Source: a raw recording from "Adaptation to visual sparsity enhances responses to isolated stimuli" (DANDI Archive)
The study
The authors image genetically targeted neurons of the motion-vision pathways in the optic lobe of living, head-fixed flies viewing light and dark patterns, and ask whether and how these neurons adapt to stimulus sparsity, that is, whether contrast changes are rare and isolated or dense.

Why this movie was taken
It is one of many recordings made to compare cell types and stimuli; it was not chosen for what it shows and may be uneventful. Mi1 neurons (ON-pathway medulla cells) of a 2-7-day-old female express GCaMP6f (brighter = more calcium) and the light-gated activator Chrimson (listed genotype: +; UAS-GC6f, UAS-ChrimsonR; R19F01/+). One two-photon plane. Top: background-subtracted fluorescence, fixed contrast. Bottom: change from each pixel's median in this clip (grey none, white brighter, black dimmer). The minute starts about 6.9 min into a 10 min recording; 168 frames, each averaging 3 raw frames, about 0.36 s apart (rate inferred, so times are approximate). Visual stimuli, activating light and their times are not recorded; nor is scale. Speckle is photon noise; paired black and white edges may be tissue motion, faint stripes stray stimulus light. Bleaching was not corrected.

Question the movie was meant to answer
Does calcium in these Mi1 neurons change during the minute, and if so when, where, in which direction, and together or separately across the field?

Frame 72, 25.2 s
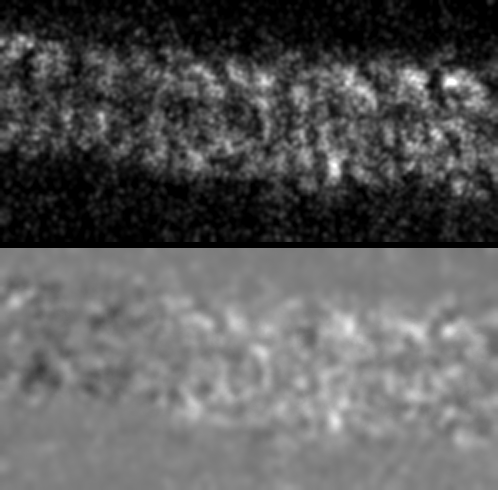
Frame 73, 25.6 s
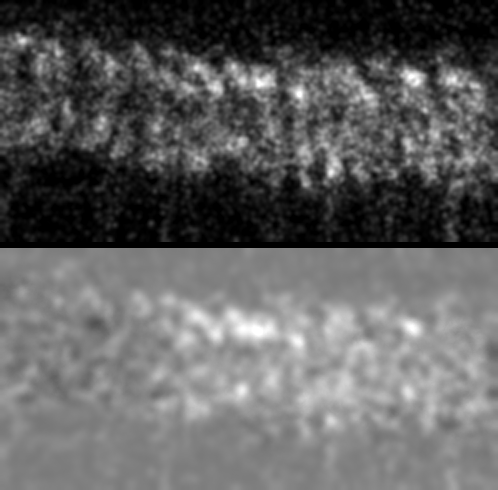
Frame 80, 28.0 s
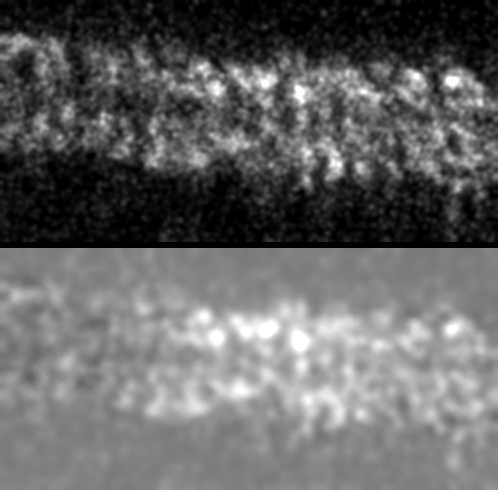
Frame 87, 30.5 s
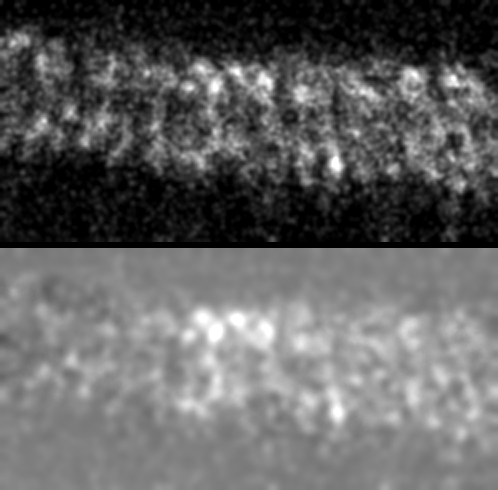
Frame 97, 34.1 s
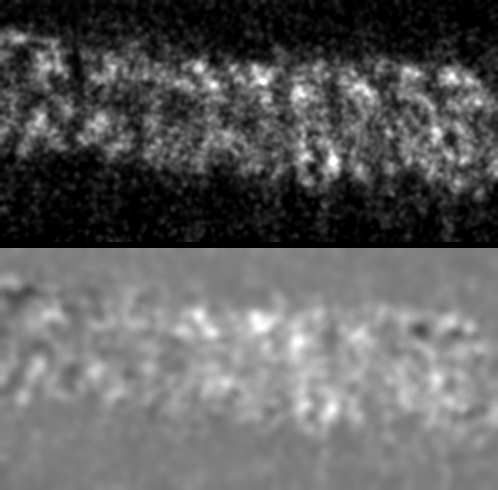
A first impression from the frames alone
The two large rises run in opposite directions: the first peaks fast and eases, the second keeps building. Seen: in the first rise the row reaches about 55-65% within two to three frames, then sinks toward 36-50% by 36-38 s. In the second it goes 20%, 34%, 48%, stays near 43-60%, then reaches 65% and 79% about 4 s after onset. A single fixed step response with one adaptation time constant would not produce both. Inference: stimulus statistics may differ between epochs (dense or steady versus accumulating contrast), or responsiveness may recover or be enhanced after the low epoch. This bears directly on sparsity adaptation.

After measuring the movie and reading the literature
Two visual responses climb differently; movement clouds why
In one fly's Mi1 visual neurons, one 15-second rise in calcium peaks early and eases while the next ends higher and is still climbing when the clip stops, but that last climb coincides with the tissue sliding back into place, and in the one other fly that could be compared the order of shapes was not repeated.

The test that most weakens this finding comes first. During the second rise the row is displaced by 1.0-2.2 displayed pixels (frames 157-164), and the final climb begins as it returns to rest; brightness and position correlate at r=0.85. In-plane movement elsewhere in the clip changed brightness little, but only three frames were displaced as far, and axial movement cannot be tested. The building shape is therefore seen but not cleanly attributable to calcium.

What is seen: in one recording, two rises. The first climbs in about 1.5 s, peaks at 67% and eases to 40-46%. The second climbs to a 57-60% shelf, then to 98-99% as the clip stops. The higher end level is firmer than the shape: it exceeds 33 of 33 first-rise frames at the same tissue position, and the row still gains from 76 to 99% while at rest. The end step is beyond noise, is positive in 16 of 16 segments and has a map that repeats between two frames. Its pattern differs from the first rise, which could mean other cells responded or the plane shifted.

'Opposite directions' is partly a product of excerpting: 15 s of one rise is set against 4.6 s of another. In a matched window the first is flat and the second climbs at 13.2 +/- 2.6 %/s, or 5.6 +/- 3.6 without its last three frames. Averaging three raw frames and smoothing blur fast kinetics but cannot make a 38% step; per-frame background subtraction cannot make a structured one. A one-plane excerpt can hide both axial motion and a later peak.

On cause, one other fly can be compared (1 of 5 opened). It switches within one frame of main at 3 of 3 strong switches, so a shared script, probably visual, is likely but inferred. Its two blocks differ greatly in size; its first builds then eases, and its second does not build overall. The contrast thus repeats in 0 of 1. Against a tidy story, that second block also climbs in its last four frames, weaker switches do not match, and fine fluctuations are not shared. Late easing of the first block occurs in 2 of 2 flies.

Different stimulus content is the likeliest cause (about 65%), movement next (about 20%). Dense, sparse or accumulating contrast, and recovery after quiet, are untested; the one-time-constant argument assumes equal input and does not apply. I claim nothing beyond this recording.

Nearest opened paper: PMC6845231, Mi1 calcium to ON flashes; PMC8967382 cites Mi1 contrast adaptation. The source's full text was unavailable; its abstract reports statistics-dependent responses in general. What remains new is small: one unexplained difference between two blocks.

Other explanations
(1) Movement or focus change made the climb: about 20%. FOR: r=0.85 with position, climb as tissue returns; structure match dips to 0.79 at 157-160. AGAINST: small in-plane effect elsewhere (only 3 comparable frames); final level exceeds 33 of 33 same-position first-rise frames; rise continues at rest. Axial motion untestable.

(2) Same stimulus, with responsiveness recovered or enhanced after the quiet block: about 6%. FOR: about 14 s of low signal precedes it and its final level is higher. AGAINST: a low period also preceded the first rise; in the one aligned fly the second block is far smaller. Needs stimulus times and repeats, which are absent.

(3) Chrimson drive: about 4%. FOR: genotype. AGAINST: a fly without Chrimson switches at the same frames.

(4) Stray light: about 2%. FOR: small background shifts. AGAINST: end step is about 10 tissue units against about 0.4 off tissue, though background subtraction hides uniform light.

(5) Other, including spontaneous or behavioural state change: about 3%; no behaviour record.

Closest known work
Nearest opened: PMC6845231 (passages). Mi1 calcium rises selectively to ON and is shown for 5 s full-field flashes. Same: cell type and direction. Differs: known simple stimulus, averaged over flies. Left as new: only that in one recording two consecutive long rises differ in shape and final level.

PMC8967382 (passages): cites Matulis et al. 2020 that Mi1 shows almost instantaneous, strong contrast adaptation. Same: adaptation in Mi1. Differs: easing here takes many seconds. Matulis 2020 was not available.

PMC10522332 (passages): says contrast adaptation reported in the fly is faster than 1-2 s; it studies turning behaviour.

PMC8371135 (abstract only): OFF-pathway inputs; other cells.

Source study (abstract only): stimulus statistics change early visual responses; a general case that could cover this.

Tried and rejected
Duplicate or spliced frames: none in 6 of 6 movies. Noise as source of the end step: rejected. Stray light: too small. Layer split: 3 of 3 layers build in the second rise. Shared fine waveform with 844: not found. Withdrawn from my first draft: motion as a minor issue only; 844's shapes as 'nearly the reverse'; the end step as recruitment of additional columns; background dips as switch markers. Exponential fit of the second rise is open-ended and not used. First end-step map correlations shared a reference and were redone. One position test crashed in a check and was completed in a check. Not possible here: trace beyond 59.3 s, stimulus sorting, axial-motion check.

